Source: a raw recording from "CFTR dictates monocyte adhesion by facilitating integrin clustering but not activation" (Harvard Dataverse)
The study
The authors examine how CFTR, the channel mutated in cystic fibrosis, bears on monocyte adhesion and on integrins, the adhesion receptors. Other parts use superresolution microscopy; integrins are not labelled here, so their clustering and activation cannot be seen.

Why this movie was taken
It is one of many flow-chamber recordings from three experiment days, with or without the chemokine CCL2 and with 0, 10 or 50 µM CFTR inhibitor, made to compare conditions. This one (14 September 2022) has 50 µM inhibitor (compound and timing not recorded) and, inferred from its folder label, no CCL2. The paper describes a chamber coated with P-selectin and ICAM-1. Monocyte source, shear stress and time since flow began are unknown. 'Adherence' is the assay name, not a description of each cell. Single transmitted-light view, DIC-like relief, no fluorescence; dark bands at top or bottom appear to be channel walls. Flow runs right to left (inferred). 24 raw frames, 0.1 s apart (inferred), 0 to 2.3 s; 512 x 512 px, about 0.97 µm per pixel (inferred). Fixed contrast, no registration or shading correction. Cell density differs between fields, and so short a clip cannot show slow changes.

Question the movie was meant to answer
How do monocytes given this inhibitor dose without CCL2 behave on the coated surface under flow?

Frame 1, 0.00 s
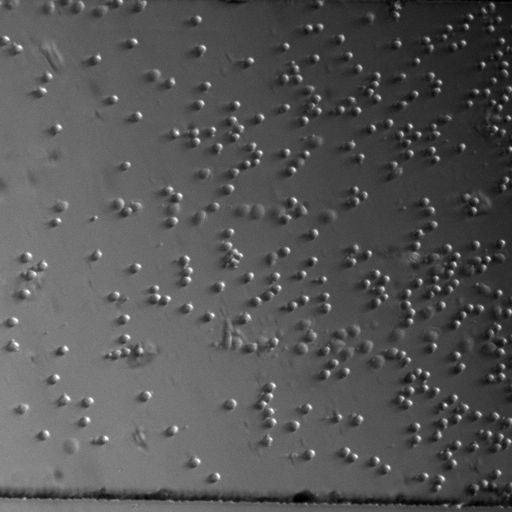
Monocytes patrol the blood and leave it by first catching on the vessel wall, and this chamber rebuilds that wall with two ligands. P-selectin binds PSGL-1 on the cell through fast, short-lived bonds that tether it and let it roll. ICAM-1 binds β2 integrins such as LFA-1, which hold firmly only once activated. In vivo, chemokines such as CCL2 supply that activating signal through CCR2. Here CCL2 is apparently absent and CFTR is inhibited, so the test is whether the cells roll, arrest or wash away when the channel is impaired without the chemokine cue.

Many monocytes already lie at one focal level, presumably the coated floor, as sharp, round bodies about 11 µm across. Few look flattened, so they have spread little, if at all; a few carry small knobs, which could be protrusions, blebs or attached debris. Cells are denser toward the inferred upstream side, and many sit in short chains or clumps, perhaps because captured cells help catch others, though uneven delivery or prior clumping would also do this. Larger, blurred cells, concentrated in a band across the chamber's middle, lie outside the focal plane and are probably not bound to this surface. A single frame cannot distinguish rolling, firm arrest or mere settling.

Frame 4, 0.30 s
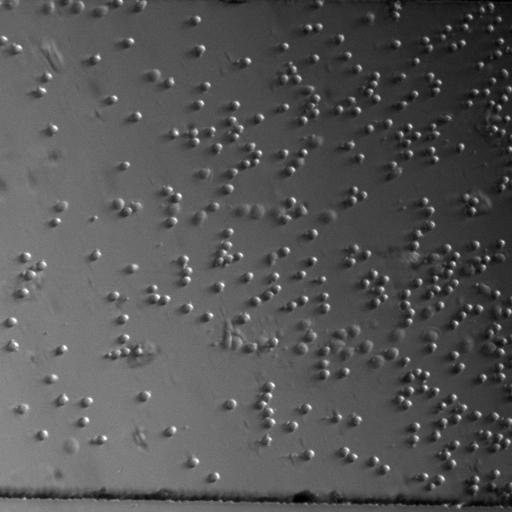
Monocytes are creeping downstream at very different speeds, which fits selectin-supported rolling better than uniform arrest, but a few are already breaking free. About three-quarters of focal-plane cells shift a micrometre or less in 0.3 s, too little to separate very slow rolling from a pause. A few isolated cells on the sparse downstream side advance about 3–4 µm, while one beside the mid-chamber blurred group covers roughly 9 µm, near 30 µm/s, and joins a short column of cells. Stage drift would move everything together, yet the blurred cells stay put. That stillness also refines my earlier reading: they are probably held on another surface rather than floating in the stream.

A sharp cell touching the blurred group fades at 0.10 s and is gone by 0.20 s, when a faint streak about 240 µm long runs downstream from there. That is near 2.5 mm/s, so it has most likely left the floor for the stream. Another cell at the upstream edge vanishes into a streak at 0.30 s. The slower spread of speeds probably reflects how many P-selectin–PSGL-1 bonds each cell holds, with drag breaking rear bonds as new ones form in front. In one tight clump the cells rearrange at 0.20 s, one briefly blurring, then settle again. Shear is unknown, and the inhibitor's contribution cannot be judged from this field alone.

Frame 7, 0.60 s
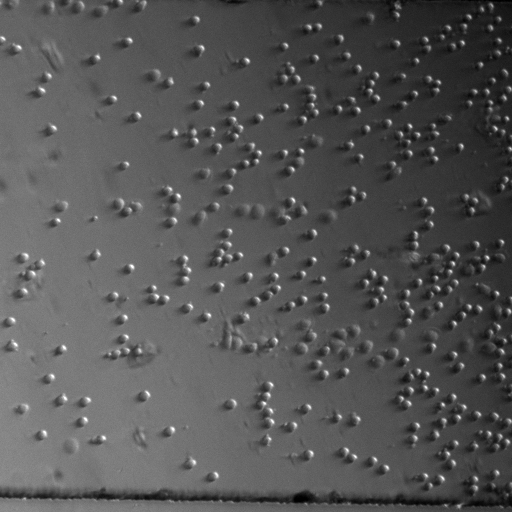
The monocytes keep rolling unevenly, and contact with another cell does not reliably stop them. The fast cell that reached the short column beside the blurred mid-chamber group has moved on, travelling another 7 µm in 0.3 s (about 22 µm/s) and leaving the column behind. That weakens my idea that captured cells help catch others, at least for this one. Its sustained travel along the floor fits P-selectin–PSGL-1 bonds too few or too brief to hold it, without enough active integrin on ICAM-1 to arrest it, though neither is visible here.

Several other cells advance about 3–4 µm, while most neighbours move 1 µm or less, so slow and fast rollers coexist under presumably similar flow. The tight clump, already settled at 0.30 s, keeps its new bent shape while its downstream cells edge forward a little, so its rearrangement was brief. The cell released at the upstream edge does not come back: its streak runs on to the far end of the field at 0.40 s, at least 290 µm in one frame. At nearly 3 mm/s it is over a hundred times faster than the fastest roller, so it is being carried by the stream. Nothing here isolates the inhibitor's effect.

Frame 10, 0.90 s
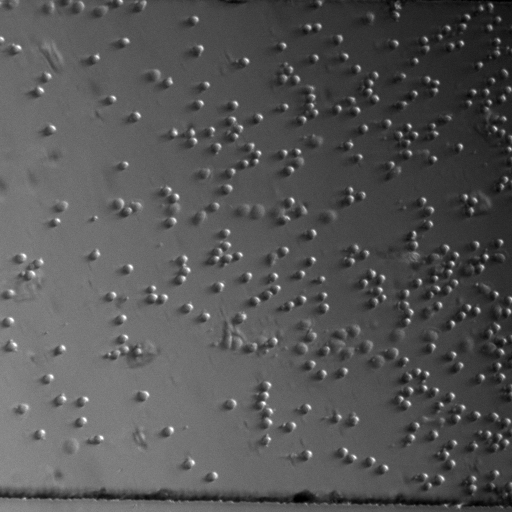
Rolling here includes abrupt skips as well as steady creep, and a skip and a loss begin alike. At the sparse downstream end, a monocyte beside a small clump barely moves for about 0.2 s, then smears and reappears sharp about 12 µm downstream. Most of that travel falls within roughly 0.1 s, so it moved near 100 µm/s or more, then was still at the floor's focal level. This is what losing the last load-bearing bonds would look like, with P-selectin–PSGL-1 probably catching the cell again, although one sharp frame cannot prove recapture.

At 0.90 s two cells in upstream groups are smeared. One has already drawn a faint streak about 130 µm long, so it is entering the stream; the other could be mid-skip or lifting off. At 0.70 s a fainter streak crosses some 450 µm of the field in one frame, probably a cell carried past freely from upstream at more than 4 mm/s. Meanwhile, the fast roller beside the blurred mid-chamber group advances another 6 µm, and most neighbours move about 1 µm or less. Pauses therefore need not mean integrin arrest, since a held cell can let go within a tenth of a second.

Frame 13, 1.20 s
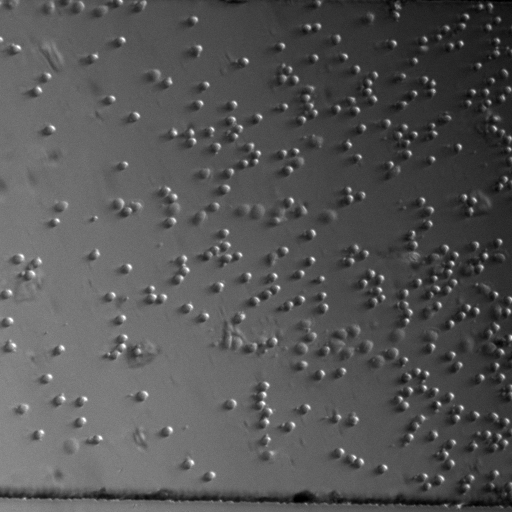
The monocytes are held by few enough bonds that single cells break loose abruptly, and this interval has the longest skip so far. Near the chamber wall, a monocyte stays almost still until 1.00 s, smears, and appears about 37 µm downstream beneath the end of a short column. Most of that travel takes 0.1 s, near 350 µm/s, so selectin bonds probably carried little load for part of it. It is still blurred, so recapture is unproven.

Nearby, another cell jumps about 11 µm, then pauses against a neighbour. The two smeared upstream cells meet different fates. One is sharp again at 1.00 s about 17 µm downstream, touching a neighbour, so it skipped. The other has no landing place: its streak continues at 1.00 s for at least 280 µm to the far end of the field, near 3 mm/s, so it is lost to the stream. The landings partly revive my idea that captured cells help stop others, perhaps by slowing flow locally or blocking the way, though crowding makes such contacts likely. The fast roller covers another 8 µm but loses some focus. Most neighbours shift about 1 µm or less, so release remains a minority behaviour.

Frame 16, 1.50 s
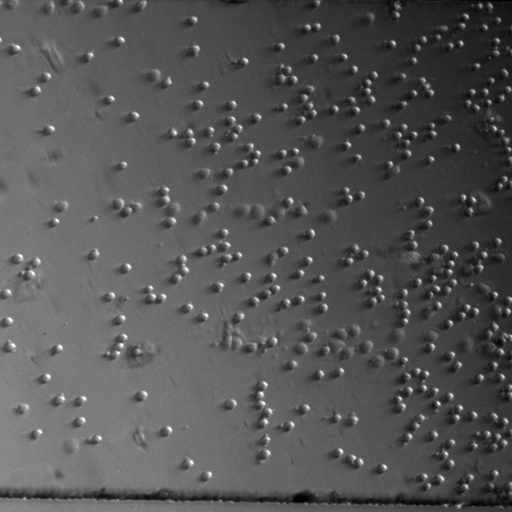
The coated floor can recatch a monocyte after a long skip. The cell that shot about 37 µm near the chamber wall is now sharp; it drifts about 3 µm in the first 0.1 s, then only about half a micrometre per 0.1 s, a drop from roughly 350 to about 5 µm/s. That answers my doubt about recapture: new P-selectin–PSGL-1 bonds probably loaded within about 0.1 s, although slower flow beside the neighbouring column could have helped. It still advances at an ordinary roller's pace, so this is recapture into slow rolling rather than proven integrin arrest.

What appears to be the same fast roller covers about 10 µm and regains focus, so its earlier blur was not lasting detachment. Within groups, cells slip past one another: one slides about 8 µm to sit alongside its neighbour, and in a trio the leading cell pulls ahead while the rear one barely moves. Contacts therefore hold cells only loosely. Most others shift about 1 µm or less, and I see no comparable long skip or clear loss of a floor cell into the stream.

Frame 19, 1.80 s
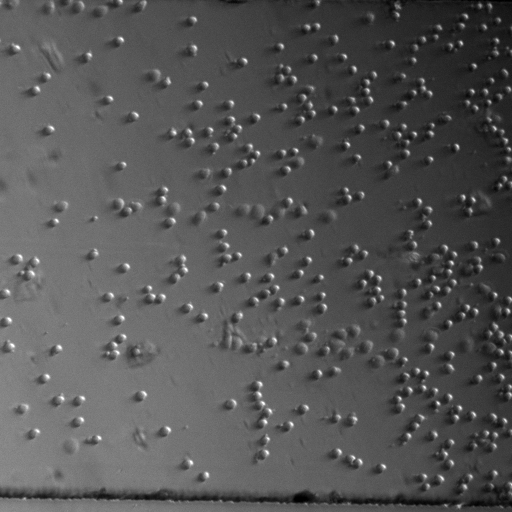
Three monocytes leave the floor in quick succession, and the first may have helped dislodge the other two. A sharp cell in a dense upstream group fades at 1.60 s and throws a streak downstream. A streak in line with it runs on to the far end of the field at 1.70 s, at least 330 µm in one frame or more than 3 mm/s. This path crosses two cells lying end to end at mid-field, which had been creeping ahead of their group. Both are still there but dimmed and smeared at 1.70 s, and both are gone by 1.80 s, leaving streaks from their position and no new sharp cell. A passing cell could have struck them or briefly raised the drag on them; the timing fits, though coincidence remains possible and no contact is resolved.

Such speeds are about ten times those of the long recaught skip, which suggests that recaught cells stay slowed near the floor while lost ones reach the stream. Elsewhere recapture still works. An upstream cell blurs, moves about 7 µm, then stops beside a neighbour by 1.70 s, while the fast roller covers about 8 µm. Most cells shift about 1 µm or less, so their hold outlasts this interval, whether by many selectin bonds or some integrin; a comparison field is needed to judge the inhibitor.

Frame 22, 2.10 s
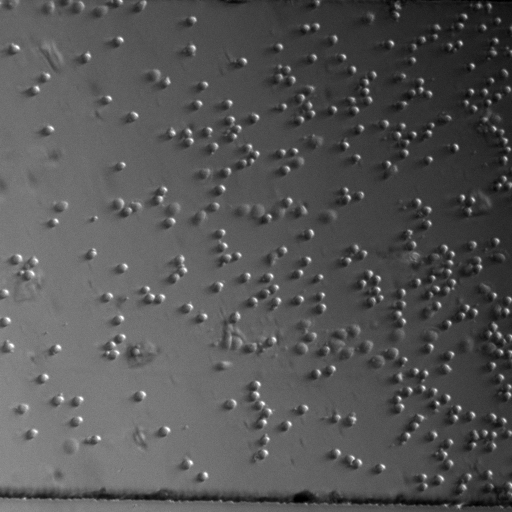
Monocyte bonds keep failing abruptly, and cells released at similar moments meet different fates. The fast roller, now just downstream of the blurred mid-chamber group, smears at 1.90 s, draws a streak about 50 µm long at 2.00 s, and by 2.10 s is a compact but still elongated body about 58 µm from where it was at 1.80 s. The streak implies roughly 500 µm/s, some twenty times its earlier rolling speed yet far below the 3 mm/s of cells lost to the stream. It was therefore probably still slowed close to the floor, and the shortening suggests braking by new P-selectin–PSGL-1 bonds, though recapture is not yet proven.

Upstream, another monocyte thins to a faint smear at 2.00 s, and by 2.10 s a faint streak more than 300 µm long runs downstream of it, so it has left the floor. A cell at the edge of a clump along this path moves about 6 µm by 2.10 s, perhaps jostled as it passed. A cell blurred beside a neighbour at 1.80 s sharpens and nearly stops by 1.90 s. One cell in a short column slips about 4 µm out of line, while most others shift 1 µm or less. Release remains a minority event, and the inhibitor's contribution is still unresolved.

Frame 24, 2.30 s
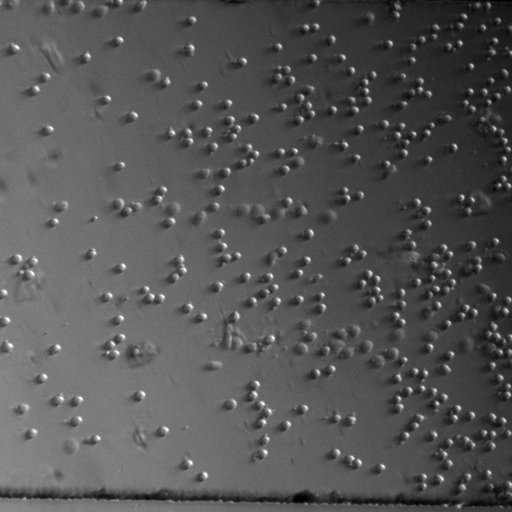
The floor did recatch the long-travelling fast roller, but only loosely. It is sharp and nearly round at 2.20 s after advancing about 3–4 µm, resolving my doubt about its recapture, then smears again and moves another 5–6 µm by 2.30 s. The new P-selectin–PSGL-1 bonds were probably too few to hold it.

In a dense upstream clump, a cell blurs at 2.20 s and settles beside another about 15 µm downstream of its start. An isolated mid-field cell becomes smeared at 2.30 s, probably beginning its own release. The cells left beside the blurred mid-chamber group hardly advance, and about nine in ten tracked cells shift 1 µm or less over these 0.2 s.

Across these 2.3 s, then, most monocytes stay held or roll slowly, while a minority skip, are recaught or leave. The clip cannot show whether the slow majority use activated integrin, or whether CFTR inhibition caused the releases; that needs matched fields without inhibitor and with CCL2.

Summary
Selectin bonds hold monocytes against flow by continually forming and breaking, while firm arrest needs activated β2 integrin on ICAM-1. Between 0 and 2.3 s most cells stay at the floor's focal level and creep downstream, typically 3–8 µm (median about 5 µm, or 2 µm/s). This fits slow rolling on P-selectin, although neither bonds nor integrins are visible. A minority release abruptly. One skips about 37 µm by 1.20 s, is recaught beside a column of cells, and rolls slowly afterwards. The fast roller travels at about 20–30 µm/s until 1.80 s, streaks about 58 µm by 2.10 s, is briefly recaught at 2.20 s, then smears again.

At least seven cells appear lost to the stream: one by 0.20 s, one at 0.30–0.40 s, one at 0.90–1.00 s, one at 1.60 s, two by 1.80 s and one at 2.00–2.10 s. Where their faint streaks can be measured they imply about 2.5–3 mm/s, several times faster than any recaught skip.

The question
The movie answers this partly. With inhibitor and apparently no CCL2, monocytes stay on the surface under flow mostly as slow rollers, with a few motionless cells and a few that skip or leave. Comparing 0.00, 0.60, 1.20, 1.80 and 2.30 s shows the creeping; 1.20–1.50 s shows release and recapture, 0.90–1.00 and 1.60–1.80 s loss, and 2.00–2.30 s another release with loose recapture.

Other fields from the same day, measured over the same 2.3 s, give context. Median creep is similar without CCL2 whether inhibitor is absent (about 5 and 7 µm in two fields) or present (about 5 µm in another 50 µM field), so the slow rolling here is not clearly an inhibitor effect. In one CCL2 field without inhibitor about four-fifths of sharp cells do not move, whereas in one CCL2 field with 50 µM inhibitor most still roll. That would fit inhibition blunting chemokine-triggered arrest, but single fields cannot establish it. Neither integrin state nor lasting arrest is visible. Longer, replicated fields across doses at known shear are needed.

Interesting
1. The fastest sustained roller later made the longest traced skip, at roughly 500 µm/s, well below the speed of lost cells. High rolling speed may reveal too few bonds and predict release, and a cell still slowed near the floor may be the one that can be recaught. Confidence is low, from one cell. Tracking many cells at higher frame rates, with PSGL-1 levels measured, would test it.

2. Release may spread from cell to cell. The two cells lost by 1.80 s came from the tight clump that rearranged at 0.20–0.30 s, and a cell freed upstream at 1.60 s apparently streaked across them just before they went. By contrast, the 37 µm skipper settled beside a column. Neighbours may knock cells loose or shelter them. Confidence is low to moderate, since no collision is resolved. Varying cell density and comparing release after near passes with release at other times would test it.

3. A few sharp, isolated cells, well under a tenth of those tracked, do not measurably move in 2.3 s while others creep past. They may have active integrin without added chemokine, or be stuck nonspecifically. I am confident of the stillness, not its cause. β2-blocking antibody, uncoated controls and stepped shear could separate these.

